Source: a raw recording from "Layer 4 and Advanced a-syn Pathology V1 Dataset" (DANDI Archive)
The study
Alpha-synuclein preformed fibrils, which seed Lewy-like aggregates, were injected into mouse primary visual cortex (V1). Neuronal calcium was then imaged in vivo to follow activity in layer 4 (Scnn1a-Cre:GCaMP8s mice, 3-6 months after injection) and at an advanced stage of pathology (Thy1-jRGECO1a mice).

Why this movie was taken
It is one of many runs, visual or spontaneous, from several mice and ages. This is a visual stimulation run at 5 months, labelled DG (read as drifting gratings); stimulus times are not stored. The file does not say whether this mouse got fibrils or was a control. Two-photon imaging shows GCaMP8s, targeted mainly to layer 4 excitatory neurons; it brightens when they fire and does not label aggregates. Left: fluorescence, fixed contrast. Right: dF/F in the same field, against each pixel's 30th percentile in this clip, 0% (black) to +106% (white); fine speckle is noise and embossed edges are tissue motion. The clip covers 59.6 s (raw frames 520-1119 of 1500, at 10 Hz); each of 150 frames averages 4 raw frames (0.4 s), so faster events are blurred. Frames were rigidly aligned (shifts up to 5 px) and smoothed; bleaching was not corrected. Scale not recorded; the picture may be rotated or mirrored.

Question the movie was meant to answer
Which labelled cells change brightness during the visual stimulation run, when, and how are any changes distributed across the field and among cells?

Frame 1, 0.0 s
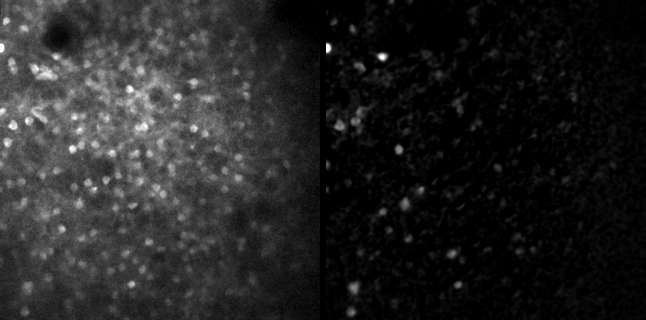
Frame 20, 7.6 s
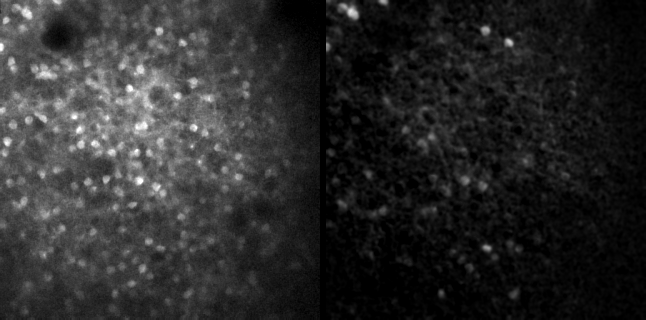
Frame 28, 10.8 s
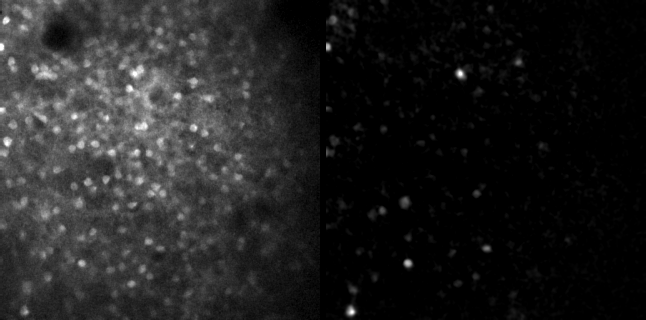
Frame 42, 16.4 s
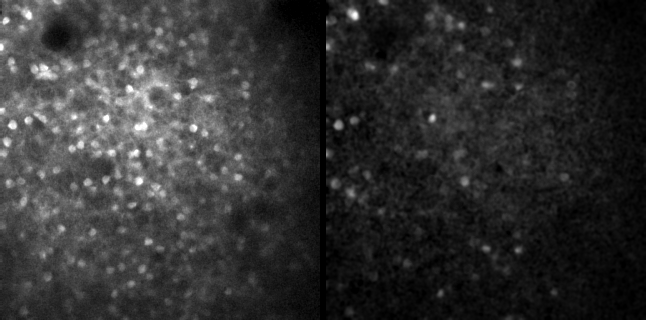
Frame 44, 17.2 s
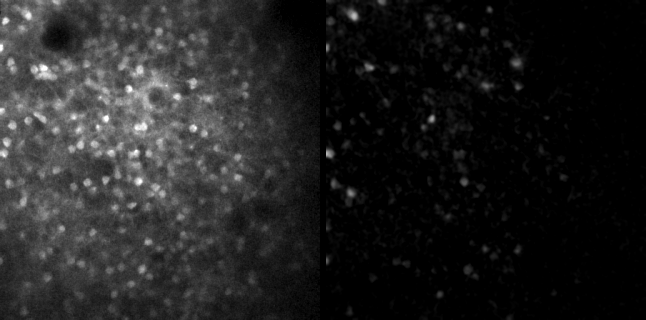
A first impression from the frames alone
A roughly 9 s ordered sequence of layer 4 neurons returns about 44 s later, under different field-wide brightness. Seen: the neuron beside the vessel, the edge neuron and its neighbour, and later the neuron below the centre are active at 0-3.2 s and again at 44-48 s. The earlier measurement found 15 of 26 cells returning (about 6 expected by chance), with peak-order correlation 0.93. The field is very dark at 3.2 s but bright at its counterpart, 47.2 s, so the somatic order does not simply follow the field-wide brightness swing. Inference: a repeated grating block, a recurring running or arousal state, or internally generated replay. It was seen once and the match fades after about 9 s, so a fixed 44 s cycle is not established.

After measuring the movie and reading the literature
Two neuron groups relight together 44 seconds later
In one mouse's visual cortex, 22 of 44 neurons active in the first nine seconds, mostly in two bursts about eight seconds apart, were active again 44 seconds later; this happened once, its cause is untested, and a neuron-by-neuron order is not shown.

What is untested comes first. There is no stimulus, running or pupil log, and only 600 of 1500 raw frames are supplied, so the cause cannot be established. The event was seen once, in 1 of 6 movies.

In this run, labelled as drifting gratings, scattered layer 4 neurons of mouse visual cortex light up in brief groups. The first reader proposed that a 9 s ordered sequence returned 44 s later. The return of the same cells is real; the fine sequence is not shown.

Away from the picture edge, 22 of 44 cells peaking in the first 9 s peak again 44 s later. Keeping the population's own correlations, other lags outside 104-116 frames give at most 8. Without the first two frames it is 15 of 31, against at most 5. No window in five other movies reached this fraction; the best was 7 of 16. Independent shuffles agree. Six of eight inspected cells are clear, compact bodies in both episodes, and field brightness follows a different course (correlation 0.21).

The returning cells form mainly two bursts: A as the clip opens and at 44.0 s, B near 8 s and at 51.6 s. A's return exceeds shuffles; B's, tested alone, does not quite (0.90 against 1.00). The high order correlation is mostly built in, because shuffled data score about 0.9 under the same selection. Unrestricted, order is 0.73 overall but 0.27 within A and 0.15 within B. "A before B" repeats once.

Several results weaken a special reading. A whole-clip lag test without the end frames falls just short (6.2 against 6.4). Cubic detrending hides the match. Single groups return as strongly in spontaneous movies, where two groups also often share a lag (16 and 40 of 81 starts, against 20 here). Background rings recur partly too. Three other grating runs lack the 44 s lag although planted repeats were found, which argues against a shared stimulus cycle.

My inference, about 55%, is renewed responses of similarly tuned neurons to similar gratings. A recurring state or spontaneous ensemble activation is about 30%. Replay is about 3%. Nothing can be attributed to fibrils, since this mouse's injection is unknown.

The record reports no such effect and no linked paper was found. The nearest paper opened, PMC8376248, already describes recurring ensembles and persistent sequences in layer 2/3 of visual cortex; strong layer 4 grating responses are known (PMC7092962). What remains is a single layer 4 example. Averaging to 0.4 s can hide order but cannot create the return. The decisive test is to align all raw frames to stimulus and behaviour logs.

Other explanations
(1) Recurring running, arousal or eye-position state, or spontaneous ensemble reactivation, about 30%. For: two groups 8 s apart share a best-match lag at 16/81 and 40/81 start times in the two spontaneous movies, against 20/81 here and 9, 5 and 19 of 81 in the other DG runs; single-group returns are as strong there. Against: no spontaneous window approaches 22/44 (best 7/23 and 13/47); field brightness differs. No behaviour log. (2) Fixed 44 s grating cycle common to the runs, about 5%. For: sharp lag. Against: absent in 3 of 3 other DG runs despite positive controls; other orders could have been used. (3) Motion or focus returning to the same place, about 5%. For: non-cell texture similarity is highest at lag 109 among the lags listed (0.112; others -0.132 to 0.107) and the local ring also recurs (0.47 against 0.73 for soma), possibly spill-over or neuropil. Against: residual shifts correlate at -0.26 in both axes; compact somata rise by up to 100%. The original shifts and axial motion were not available. (4) Internally generated ordered replay, about 3%: one occurrence, no fine order.

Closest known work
Nearest: PMC8376248 (opened in passages): ensembles in layer 2/3 of mouse visual cortex recur in spontaneous and grating-evoked activity, many over weeks, and the caption of Figure 4-figure supplement 3 reports temporal sequences (seqNMF) persisting across days in both conditions. Same: recurring V1 ensembles and sequences. Different: layer 2/3, not a fibril study, many sessions. Left as new here: only a layer 4 example, seen once. PMC7092962 (opened in passages): about 90% of layer 4 cells respond to drifting gratings, mean preferred response 29% dF/F; no sequence question in the passages read. PMC8643497 (opened in passages): fibril-seeded mice, layer 2/3 of somatosensory cortex, more activity and whisking-related correlation; not V1, and no sequences in the passages read. PMC6971207 (abstract only): layer 4 V1 imaging with repeated gratings. PMC3689151 (abstract only): repeating spike sequences in hippocampal slices.

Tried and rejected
Cubic detrending suppressed the match and favoured lag 81; the episodes lie near the clip ends, where such a fit distorts traces, so this shows sensitivity to baseline treatment. A 20 s lag peak after a 20 s running-mean filter was set aside as filter-prone. Best time-reversed match 0.286 against 0.346 forward, so diagonal matching alone is weak evidence of order. Duplicated or spliced frames: smallest frame-to-frame difference 4.9 grey levels. No common trial clock. Ranking single groups did not distinguish this movie: 29 of 228 overlapping groups score at least 0.9. Processing: averaging four frames to 0.4 s and smoothing can blur fine order but cannot create a return at one lag; rigid alignment and the 30th-percentile display do not explain it, since counts use the fluorescence panel with local background removed. Excerpting matters: it cuts A's onset and prevents testing further repeats.

